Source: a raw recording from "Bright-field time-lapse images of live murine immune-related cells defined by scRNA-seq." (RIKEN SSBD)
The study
The depositors filmed single live mouse cells, isolated each with an automated cell picker and profiled it by single-cell RNA sequencing, which gave its type. One set covers three cell lines (T cell, leukemia, hematopoietic progenitor), apparently imaged as a mixture (inferred from the file name); another covers primary blood CD4+ T, CD8+ T and B cells.

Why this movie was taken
It is one of many recordings pairing a cell's appearance over time with its sequencing-defined type; it was not chosen for a particular event and may be uneventful. This cell was assigned to the leukemia line. Greyscale bright field, one focal plane, 20x objective; brightness is optical contrast and depends on focus, not a reporter. 30 frames, 1 min apart, 0 to 29 min. The field is a 32 x 32 µm crop, enlarged 4x to 400 x 400 pixels (0.08 µm per pixel), so fine detail is limited. The crop appears re-centred on the cell in each frame (inferred), so travel cannot be read. Any other cell in view is of unknown type. No treatment or stimulus is recorded; medium, temperature and substrate are unknown.

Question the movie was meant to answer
What do the outline, surface and internal texture of a single leukemia-line cell look like over 29 min, and do they change?

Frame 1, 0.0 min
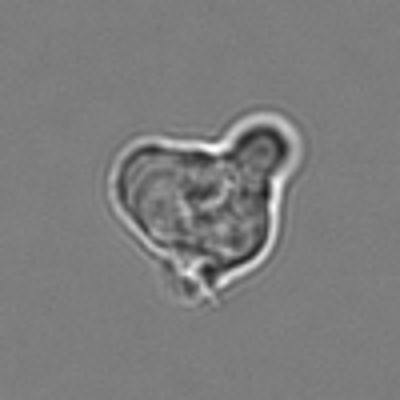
This is a single mouse leukemia-line cell, a blood-lineage cell that normally grows in suspension or only loosely attached. Its outline depends on a thin actomyosin cortex under the plasma membrane: myosin contraction raises internal pressure, actin polymerisation pushes out protrusions, and membrane-cortex linkers hold the two layers together. In other blood cells, where the cortex tears or those linkers give way, pressure inflates a smooth, round bleb, which usually retracts once a new cortex assembles beneath it. With no label and no recorded stimulus, the movie asks how this surface and the cell contents behave unprompted over 29 min.

The cell is already polarised and mechanically active rather than resting as a sphere. Its body is roughly 13 µm across, and one corner carries a smooth dome about 5 µm wide with few granules, as expected of a bleb, though a blunt actin-filled lobe could look similar. Roughly opposite, the surface is gathered into a small, irregular tuft, possibly a uropod-like rear, an adhesion or clinging debris. The middle of the cell is granular, probably organelles and vesicles, while the smoother lobe beside it may hold the nucleus. The continuous, sharp border suggests an intact membrane; one frame cannot separate motility from early stress blebbing.

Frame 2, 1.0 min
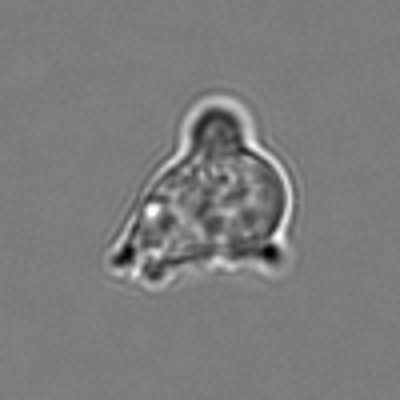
The cell has remodelled the side opposite its dome within a minute, so the cortex there is probably turning over quickly, although rolling could also change which face shows. The side that carried the small tuft is now a broad, scalloped edge about 14 µm across, drawn between two compact corners. Actin polymerisation probably spread this margin, with the corners being thick ruffles or attachment points and tension pulling the edge between them into a shallow arch. The faint fringe beyond it could be a thin lamella. My suggestion that the tuft marked a uropod-like rear now looks weaker, because this side behaves more like an active, ruffling front.

Opposite it, a smooth dome of similar width persists, now with a broader neck. It may be the same protrusion carried round as the cell turned, possibly the rear itself, or a new bleb after the first retracted; one-minute sampling cannot decide. The former smooth lobe is gone and granules fill most of the body, so the nucleus cannot be placed. A new refractile spot may be a vesicle or a surface fold.

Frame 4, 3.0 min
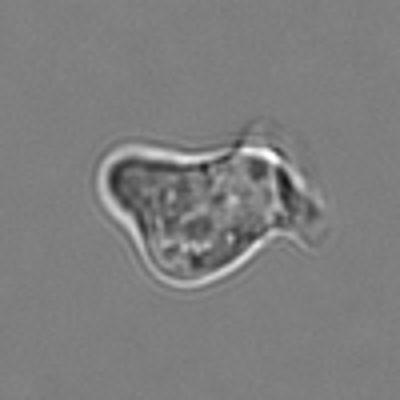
The cell keeps two unlike ends while its cortex reshapes the body between them, so it appears to have a lasting polarity axis. By 2 min it had narrowed and stretched to about 20 µm, with the smooth dome at one end and a shorter, pleated edge at the other. By 3 min that axis lies roughly a quarter turn away, and the body is shorter and bulges on one flank. Myosin contraction along the sides, displacing cytoplasm lengthwise and then sideways, would explain this; the cell may have pivoted or bent on a loose attachment.

Thin, faint veils now project from the pleated end, probably actin-driven ruffles lifting out of focus, though they could be retracting membrane. The compact knob seen on one flank at 2 min has gone, perhaps absorbed or spread into a veil.

The dome now merges broadly with the granular body, so my single-bleb reading weakens in favour of a stable lobe, although repeated blebbing there remains possible. Without readable travel, neither end can be called the front.

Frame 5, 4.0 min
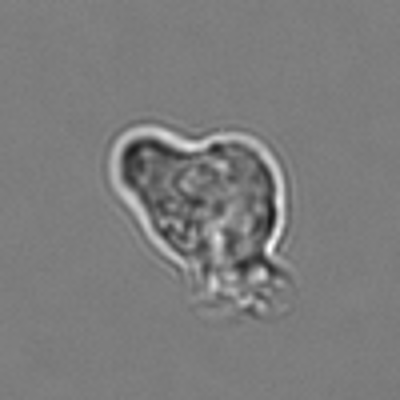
The cell is concentrating its surface folding at one end while the rest of its cortex pulls into a smooth, taut outline. The pleated end has swung toward the flank that bulged at 3 min and become a crumpled skirt about 8 µm wide, filled with refractile folds or small knobs. The veil on the opposite flank has gone, and that flank now bows outward. Cortical tension probably shifted cytoplasm across the body as actin rebuilt or gathered the folded membrane, although pivoting about an attachment there could contribute.

The dome keeps its size and place opposite the folds, which further favours a stable lobe over a single short-lived bleb. The skirt could be a ruffling front or a retracting, wrinkled rear; its shape alone does not decide.

An oval outline about 3 µm across now shows in mid-body. It is probably a vacuole or part of the nucleus brought into focus, as it looks small for a whole nucleus.

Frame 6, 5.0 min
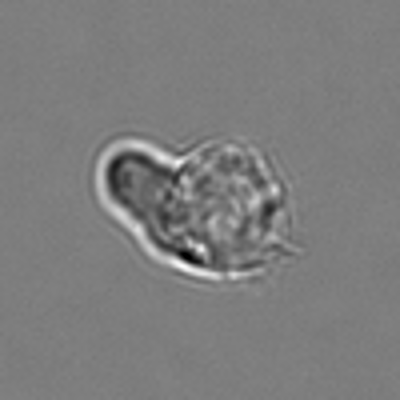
The cell has drawn in its folded membrane and set its smooth lobe more sharply apart from a rounded, granular body. The crumpled skirt has gone, leaving a faint veil and a spike about 2 µm long near that end. Its membrane may have unfolded into the margin, or the spike may be a retraction fibre. The bright rim that wrapped the outer flank at 4 min has faded to a thin, scalloped line around the body, yet stays strong along the lobe and one side. The granules beside the thin line look slightly crisper, and the cell covers no more area than a minute ago. The body has therefore more likely come level with the focal plane as the cell tilted than spread thin against the substrate.

The lobe has lengthened behind a sharper notch and its interior is clearer, with granules mostly in the body. Cortical contraction at the neck could hold them back, or the nucleus may occupy the lobe. The oval outline no longer shows, so a lasting vacuole is less likely.

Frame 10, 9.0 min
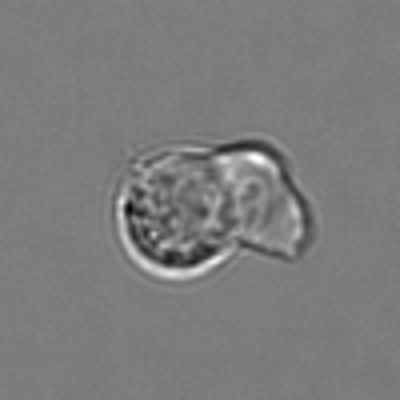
The cell has gone through an extension, rounding and re-extension cycle, dismantling its polarity and rebuilding it within minutes. It stretched at 6 min with a ruffled edge opposite the smooth lobe, then reached about 22 µm at 7 min as a waisted body crowned by a crumpled veil. Actin polymerisation probably drove the veil while cortical tension narrowed the waist. By 8 min it was nearly round, about 12 µm across, with no lobe or veil. Cell-wide myosin contraction or release from an attachment could do this, though a cell tipped end-on would also look round.

At 9 min a round, granular body bears a broad, angular flap, nearly free of granules, as expected of an actin-rich lamella that excludes organelles. Its reversed edge contrast suggests that it lies at another focal height. The ring about 3 µm across near its base may be a vacuole or a membrane fold.

The lobe is missing or hidden at 8 and 9 min, so I withdraw the stable polarity axis. In crawling neutrophil-like cells, such sheets are actin-filled and unlike the spherical blebs of detached membrane (PMC5614560), so the flap favours motile remodelling over stress blebbing. The continuous border shows only that the cell is intact.

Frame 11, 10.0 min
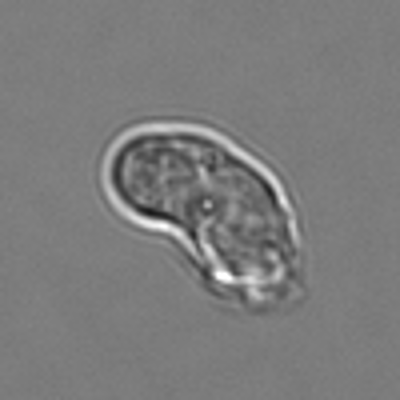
The cell has taken down the broad flap and returned to an elongated, two-ended form. That flap was absent at 8 min and gone by 10 min, so it lasted less than two minutes. The cell is now bent and about 18 µm long, with one smooth, rounded end and one folded end fringed by faint veils. Granular cytoplasm extends through both halves, whereas at 9 min the flap was nearly clear. The body may have flowed into the flap as cortical contraction squeezed it forward, leaving the flap's remains as the folds; retraction of the flap and regrowth elsewhere would look similar.

A bright line inside the concave flank, with a fainter edge outside it, suggests thin membrane overlapping or extending beyond the thick body. The ring has gone, which favours a fold over a lasting vacuole. The mid-body spot is probably a refractile vesicle.

The axis is not fixed, but this smooth-versus-folded layout keeps returning, which suggests repeated repolarisation. Front and rear remain unassigned.

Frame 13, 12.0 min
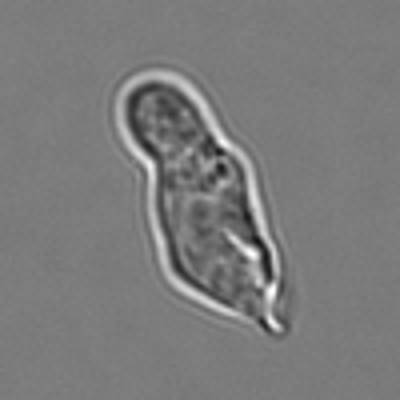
The cell spread its folded end and then gathered it in, while keeping that end opposite the smooth one. By 11 min it was a wedge fanning to about 12 µm, with a crumpled skirt and faint veils, probably actin-driven ruffles. By 12 min the fan had collapsed to a refractile ridge along one flank and a hooked tip about 2 µm long, and the body had stretched to about 23 µm and narrowed to about 7 µm. Cortical contraction around the sides would squeeze cytoplasm lengthwise, with a waist now setting off the smooth lobe; an attachment at the tip could also pull it out.

The contents are sorted: granules crowd the lobe and waist, while the smoother region toward the folded end may hold the nucleus, which weakens my 5 min guess that it sat in the lobe. In crawling leukocytes the nucleus usually leads the organelle-rich rear, so the folded end could be the front, although its hooked tip also resembles a retracting tail.

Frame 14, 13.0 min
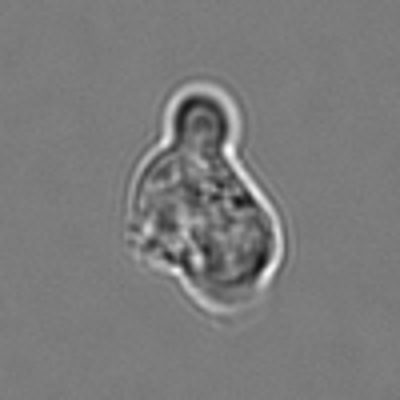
The cell has shortened and widened, with its contents drawn out of the narrowed lobe into a body now about 12 µm broad. The hooked tip is gone, and the lobe has shrunk to a smooth knob about 5 µm wide behind a tight neck. Myosin contraction around the lobe probably squeezed cytoplasm into the body, leaving the knob nearly clear while the granules lie just past the neck. This would fit a contractile rear, though a shift in cell tilt could exaggerate the change.

At the opposite end, a smooth, granule-poor cap about 2 µm deep projects beyond a dark internal arc. It may be a new bleb with the old cortex still beneath it, or a thin actin-rich lamella; the arc could also be the edge of the nucleus, since it borders a rounded region. Refractile folds now crowd one flank, probably gathered membrane or ruffles. Hook loss with new protrusion here weakens the retracting-tail reading of that end.

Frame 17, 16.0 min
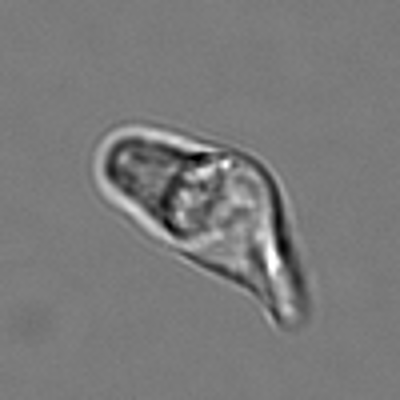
The cell rounded its body, then sent out a new sheet and stretched behind it, keeping its smooth lobe throughout. At 14 min cortical tension had probably drawn the body into a sphere about 11 µm across; the cap was gone, the lobe stood out behind a tight neck, and a folded veil rose from one flank. By 15 min a thin veil about 12 µm wide fanned out opposite the lobe, probably actin-driven, and granular cytoplasm had extended toward it. By 16 min that end had tapered into a folded flap. Its dark-edged, reversed contrast resembles the 9 min flap and suggests that it lies at another focal height.

A dark line already closed off the lobe's base at 14 min, and at 16 min the lobe, now about 7 µm wide, again lies granule-poor behind a sharp dark arc. This boundary may be a contractile cortical band or old cortex beneath a bleb, although the edge of a packed organelle mass or nucleus would look similar. The enlargement weakens my 13 min view of the lobe as a steadily squeezed rear.

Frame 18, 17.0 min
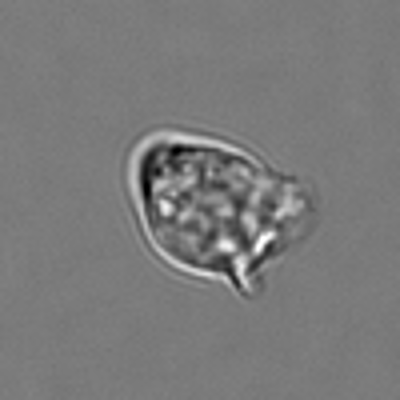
The cell has pulled in from both ends, shortening from about 21 to 15 µm and taking up its smooth lobe as a separate compartment, as it had by 8 min. Actomyosin contraction along the long axis, perhaps with release of an attachment at the flap, probably drew the body into this compact, taut pear shape, although tilting toward the viewer would also shorten it.

Granules now reach almost to the smooth end, and the dark arc has gone. Whatever kept them out of the lobe was therefore temporary, which favours a cortical constriction or old bleb cortex over a lasting internal boundary; the nucleus still cannot be placed.

The long folded flap has been reduced to a spike about 2.5 µm long, probably its gathered remnant or a retraction fibre. Beside it, a faint, rounded veil with refractile folds at its base suggests actin-driven ruffling, so this end remains active while the opposite border stays smooth.

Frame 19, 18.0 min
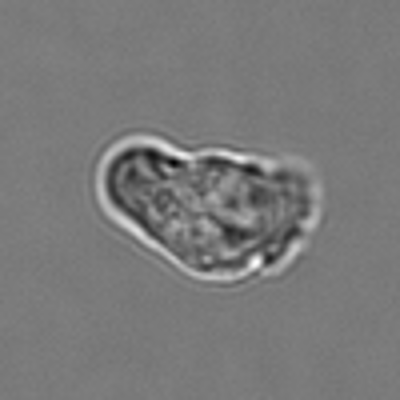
The cell has stretched again, from about 15 to 18 µm, and re-formed its smooth lobe at the same end where the body absorbed it a minute ago. A shallow waist now indents one flank, probably where cortical tension squeezes cytoplasm lengthwise. Texture continues through the waist into the lobe with no dark arc, so this lobe looks like an extension of the cell body rather than a fresh, organelle-free bleb.

The opposite end has replaced its spike and veil with a rounded, notched margin, leaving a refractile spot near the spike's former base. Small bulges, about 1–2 µm deep, lie beyond a curved internal line, much like the 13 min cap. They may be blebs over old cortex or short actin-rich lamellae; the line could also be the edge of the nucleus.

The granules look finer and fainter, which fits a flatter cell, though a focus shift would do the same.

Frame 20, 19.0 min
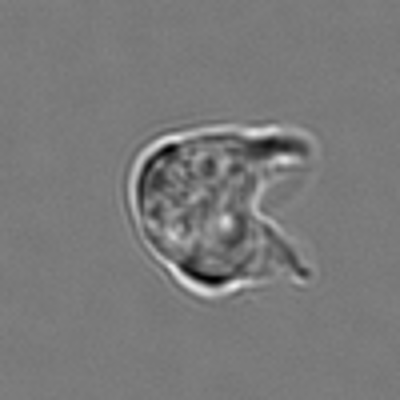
The cell has absorbed its smooth lobe once more and divided its active end into two arms, so cortical contraction and protrusion are probably working at opposite sides at once. The body has rounded to about 10 by 13 µm, with coarse granules spread throughout, probably because cortical tension pushed the lobe's contents back into it.

Where the margin was rounded and notched at 18 min, a blunt, granule-poor finger about 5 µm long and a thinner, tapering flap now flank a deep concave edge. Actin polymerisation probably extended both, as organelles are largely excluded. A faint curved line between the finger and the concave edge suggests a thin veil, so the arms could be the thick sides of one folded or cup-shaped ruffle. Retraction between two attached corners would also leave this arch. Either favours a lamellar margin over the blebs I considered at 18 min.

A bright spot with a dark crescent in the body may be a vacuole, but a fold or part of the nucleus could look similar.

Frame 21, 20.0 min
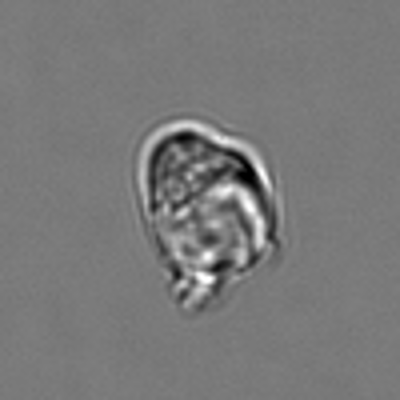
The cell has withdrawn both arms and closed the deep concavity between them, rebuilding a compact body about 11 µm wide with a smooth, rounded end opposite a small, crumpled tuft. Cortical contraction probably pulled the lamellar margin in faster than its membrane could be absorbed, leaving the excess gathered in the tuft, about 3 µm across. The tuft could also be a uropod-like rear or an attachment. It lies roughly a quarter turn from where the arms pointed, so the cell has pivoted or repolarised.

A bent, bright ridge now runs inside one flank, ending near a tiny spike. It may be an arm or veil folded back over the body, which would support the folded-ruffle reading at 19 min. An oblique line separates finely granular cytoplasm at the smooth end from coarser texture toward the tuft; an overlying fold, a cortical constriction or the nuclear edge could each produce it. The possible vacuole cannot be traced, so a transient fold or focus effect is more likely.

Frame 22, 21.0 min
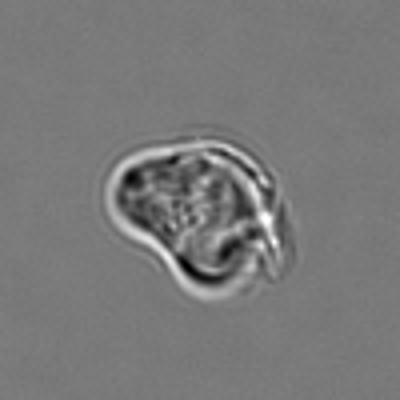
The cell has swollen a smooth dome beside its folded membrane, so it now shows two rounded ends with the folds gathered along one side. The dome is about 7 µm wide, poor in granules and set off by a shallow bend in the taut flank. The older rounded end has swung by about 60°, so the cell has probably turned; the dome may therefore have risen from the flank, and the crumpled tuft is no longer distinct. Internal pressure probably pushed the dome out where the cortex was weaker, although the turn could instead have brought a smooth face into view. The clear interior fits a bleb or young lobe, but the nucleus could lie there too.

The bent ridge seen inside one flank at 20 min is now a double line about 12 µm long that runs past the body into paired, tapering tips, with a faint veil outside. This supports a folded-back sheet, probably an actin-rich ruffle seen edge-on, over an internal boundary. The oblique line across the body has largely gone as fine granules fill the older rounded end, so it was not a lasting partition.

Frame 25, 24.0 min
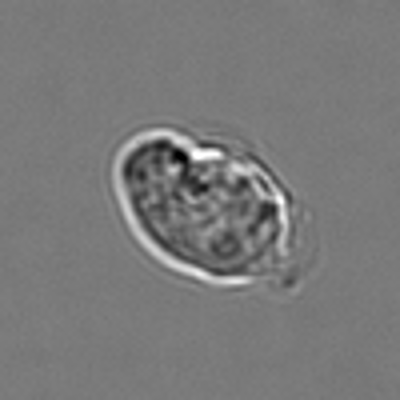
The cell has passed its swelling from one flank to the other and then squeezed itself into a smooth oval, keeping its folded membrane at one end. By 22 min the dome had flattened into a taut side while the opposite flank bulged, filled with fine granules and fringed by a very faint, broad veil. A pressure-driven shift of cytoplasm fits this better than a clear, separate bleb, though rolling could contribute. The dome was short-lived, so the nucleus is less likely to have defined it.

The double-lined sheet meanwhile crumpled into a tuft, and by 23 min a faint veil about 10 µm wide spread from that end, probably an actin-driven ruffle. By 24 min it had shrunk to a thin fringe and a small dark knob. The body is now about 16 by 10 µm, and the flank that bulged is notched around a bright fold, probably where cortical contraction gathered its slack membrane.

The folded end has stayed opposite the smooth one for three minutes, so polarity can briefly outlast individual protrusions. A ring about 2 µm across near that end may be a vacuole or a fold.

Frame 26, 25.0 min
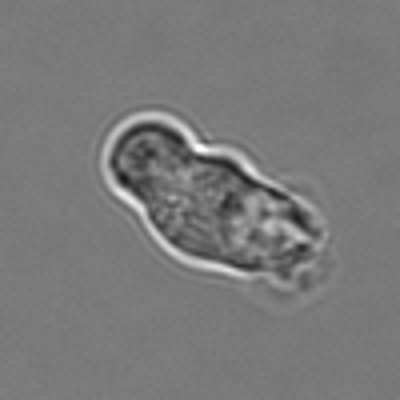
The cell has elongated again along its existing axis, from about 16 to 20 µm, and re-formed a smooth lobe about 7 µm wide at the rounded end. A ring-like cortical contraction probably made the neck: the flank notch seen at 24 min remains, and a matching indentation now faces it. That notch therefore looks more like the start of this constriction than just a place where slack membrane gathered. Texture continues through the neck with no dark arc, so the lobe is probably squeezed-out cytoplasm rather than a fresh, clear bleb.

The folded membrane along that flank has smoothed into a taut edge, perhaps unfolded to supply surface as the cell lengthened. The opposite end is crumpled and coarsely refractile, with a faint veil reaching about 2 µm beyond it, probably actin-driven ruffling. The small dark knob persists there and may mark an attachment or retained fold. The ring cannot be traced, making a lasting vacuole less likely.

Polarity has now lasted four minutes, though front and rear remain unassigned.

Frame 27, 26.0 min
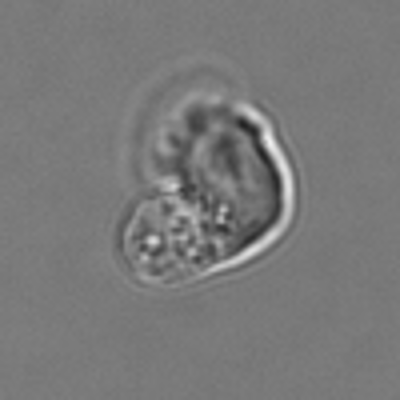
The cell has broken its four-minute two-ended layout, folding into a compact comma about 15 µm long with its contents sharply sorted. Coarse, refractile granules fill a rounded lobe about 7 µm wide, beside a smoother oval region roughly 7 by 9 µm. That oval is a more plausible size for the nucleus than any earlier candidate, with organelles probably displaced to one side of it. It is also clearly blurred, however, so granules out of focus could make it look smooth.

The granular lobe has a thin, weak border while the opposite convex flank keeps a thick rim, much as in the 5 min split. The lobe's granules are the crispest in the cell, and its projected area has not grown. The cell is therefore more likely tilted, with this lobe level with the focal plane, than locally spread against the substrate.

The remaining margin carries blurred knobs and a broad, faint fringe, probably ruffles or small blebs raised out of focus. A bright fold marks the notch between them and the lobe. Bending by one-sided cortical contraction or rolling could both explain this, so neither end can be matched to the 25 min poles.

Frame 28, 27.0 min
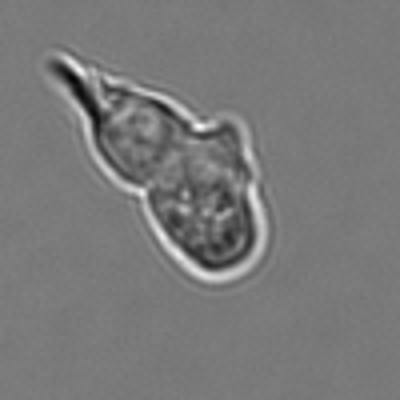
The cell has unbent from its comma into a two-part body about 22 µm long, rebuilding the layout with one smooth end and one sheet-bearing end. Cortical contraction around the middle probably squeezed cytoplasm lengthwise, as notches now face each other across a waist about 7 µm wide, while actin polymerisation probably drove out the tapering flap, about 6 µm long. Its dark, reversed contrast recalls the flaps at 9 and 16 min, suggesting a thin sheet tilted out of focus.

Coarse granules still gather at a rounded end, now opposite the flap, as at 12 min. If this is the 26 min granular lobe, its faint border has become a thick rim and its granules have lost their crispness within a minute, as expected if the lobe shifted in focal height rather than rounded up. The smooth oval has gone; finer texture fills the waist and the flap-side half, so the nucleus may be deformed there but cannot be outlined. A blunt bulge beside one notch, about 3 µm wide, may be a remnant of the knobbly margin or a small bleb.

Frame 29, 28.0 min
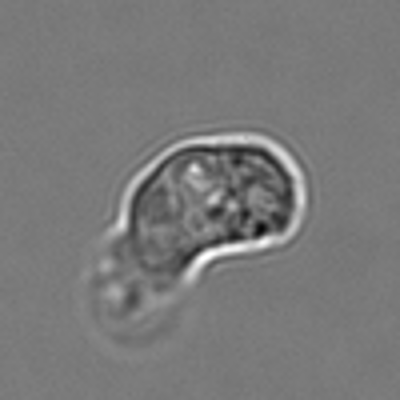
The cell has kept its polarity while rebuilding its outline, with coarse granules still gathered at the smooth end and thin membrane at the other. The waist, both notches and the blunt bulge have gone, leaving a taut, bean-shaped body about 15 µm long. The neck probably relaxed and let cytoplasm redistribute, while stronger contraction along the concave flank bent the body, although rolling could also remove the notches from view.

A faint, rounded veil about 8 µm wide with refractile knobs has replaced the narrow, dark flap, probably an actin-driven sheet spreading out of focus. It could be the same flap turned broadside, since the axis has swung about a quarter turn, or small blebs above the focal plane.

Finer texture and a curved line lie just behind the veil, where the nucleus may sit ahead of the granules. This sorting resembles 12 min and modestly favours the veil end as the front, but unreadable travel leaves that untested.

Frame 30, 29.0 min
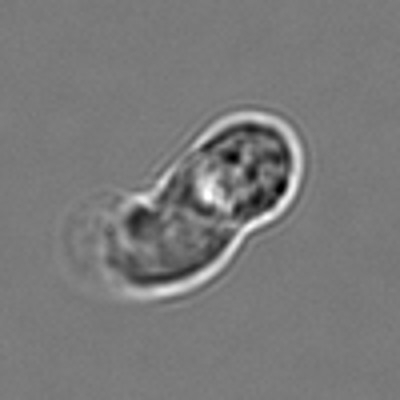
The cell has stretched along its existing axis, its body going from about 15 to 19 µm, and has closed the movie with the same sorted, two-ended layout. Coarse granules fill a taut, rounded lobe about 8 µm wide, set off by a notch on the flank that was concave at 28 min. Cortical contraction probably tightened there and pushed cytoplasm toward the veil end, where that flank now bulges, though rolling could contribute.

The veil has become fainter and nearly free of knobs, extending about 4 µm, which fits a thin actin-driven sheet better than the small blebs I considered. A dark, rounded pocket beneath a bright knob at its base may be a membrane fold or a vacuole. Finer texture fills the veil-side half, so the nucleus may lie there, but no outline confirms it.

Over 29 min the cell repeatedly rebuilt this smooth-versus-veiled polarity, withdrawing each sheet it raised and showing no steady shrinkage or accumulation of blebs. This favours active motile remodelling over progressive stress blebbing. Whether it crawled, and which end led, remains unknown.

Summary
This leukemia-line cell repeatedly polarises by rebuilding its surface. Actin polymerisation probably drives out thin sheets at one end while myosin tension keeps the rest of the cortex smooth and squeezes cytoplasm along or across the body. Neither protein is labelled, so this mechanism is inferred.

At 0 min the cell carried a smooth dome opposite a small tuft. It had stretched to about 22 µm by 7 min, was nearly round at 8 min and bore a broad, granule-poor flap at 9 min. It reached about 23 µm at 12 min, rounded its body behind a smooth lobe at 14 min, extended again by 16 min and shortened to a pear shape at 17 min. A smooth end opposite a folded side or end lasted from about 21 to 25 min. The cell then bent into a comma at 26 min, re-extended at 27 min and ended at 29 min with coarse granules in a smooth lobe opposite a faint veil. Individual flaps, arms and spikes were usually gone within a frame or two, but the two-ended layout kept returning, often along a new axis.

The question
The movie answers this clearly for outline and surface, and partly for texture. The outline changes nearly every minute, between nearly round (8 min), pear-shaped (17 min), oval (24 min) and waisted (29 min). The surface pairs a smooth, taut border with tufts, flaps or veils (0, 9, 17 and 29 min). Projected area varies between about 120 and 166 µm² without a trend, and nothing suggests progressive deterioration. Inside, granules are sometimes widespread (17 min), sometimes gathered toward the smooth end (12 and 27–29 min) and sometimes largely kept out of the smooth lobe (5, 13 and 16 min). Tilt and focus also alter texture, especially at 5 and 26 min, and the nucleus is never securely identified. Some apparent reshaping may be rolling. In the same image set, two other leukemia-line cells (plate11_14 and plate13_12) kept a smooth knob opposite a sheet-bearing end for most of their 30 min, whereas one T-line and one progenitor-line cell stayed nearly round. The layout may therefore be common in this line, but so few cells cannot show that it distinguishes it.

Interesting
1. The cell alternated between elongated (2, 7, 12, 16, 25 and 27 min) and compact shapes (8, 17 and 20–22 min). This may reflect excitable, cell-wide contractility. I am confident of the shape changes, but cell length shows no regular rhythm at this sampling and the cause is unknown. Imaging every few seconds in 3D with a myosin reporter, with and without ROCK inhibition, would test it.

2. Coarse granules gathered at the smooth end at 12 min and again at 27–29 min. Leukocytes usually carry the nucleus forward, followed by centrosome and organelles (PMC12307229), which would make the smooth end the rear. Thin fibres, possibly retraction fibres, extend from the knob of one related leukemia cell (plate11_14), which fits. Confidence is moderate for the sorting and low for the nuclear position and the rear. Nuclear and organelle dyes, with uncropped tracking, would show which end leads.

3. Dark-edged flaps at 9, 16 and 27 min probably lie at another focal height, so the cell may raise actin-rich sheets off the substrate. Neutrophil-like HL-60 leukemia cells build such free-standing sheets, and they turn less often when Arp2/3-dependent sheets are removed (PMC5614560), so here the sheets might serve reorientation. Confidence is moderate for sheets and low for function. Volumetric actin and membrane imaging, with Arp2/3 inhibition, would separate sheets from blebs.

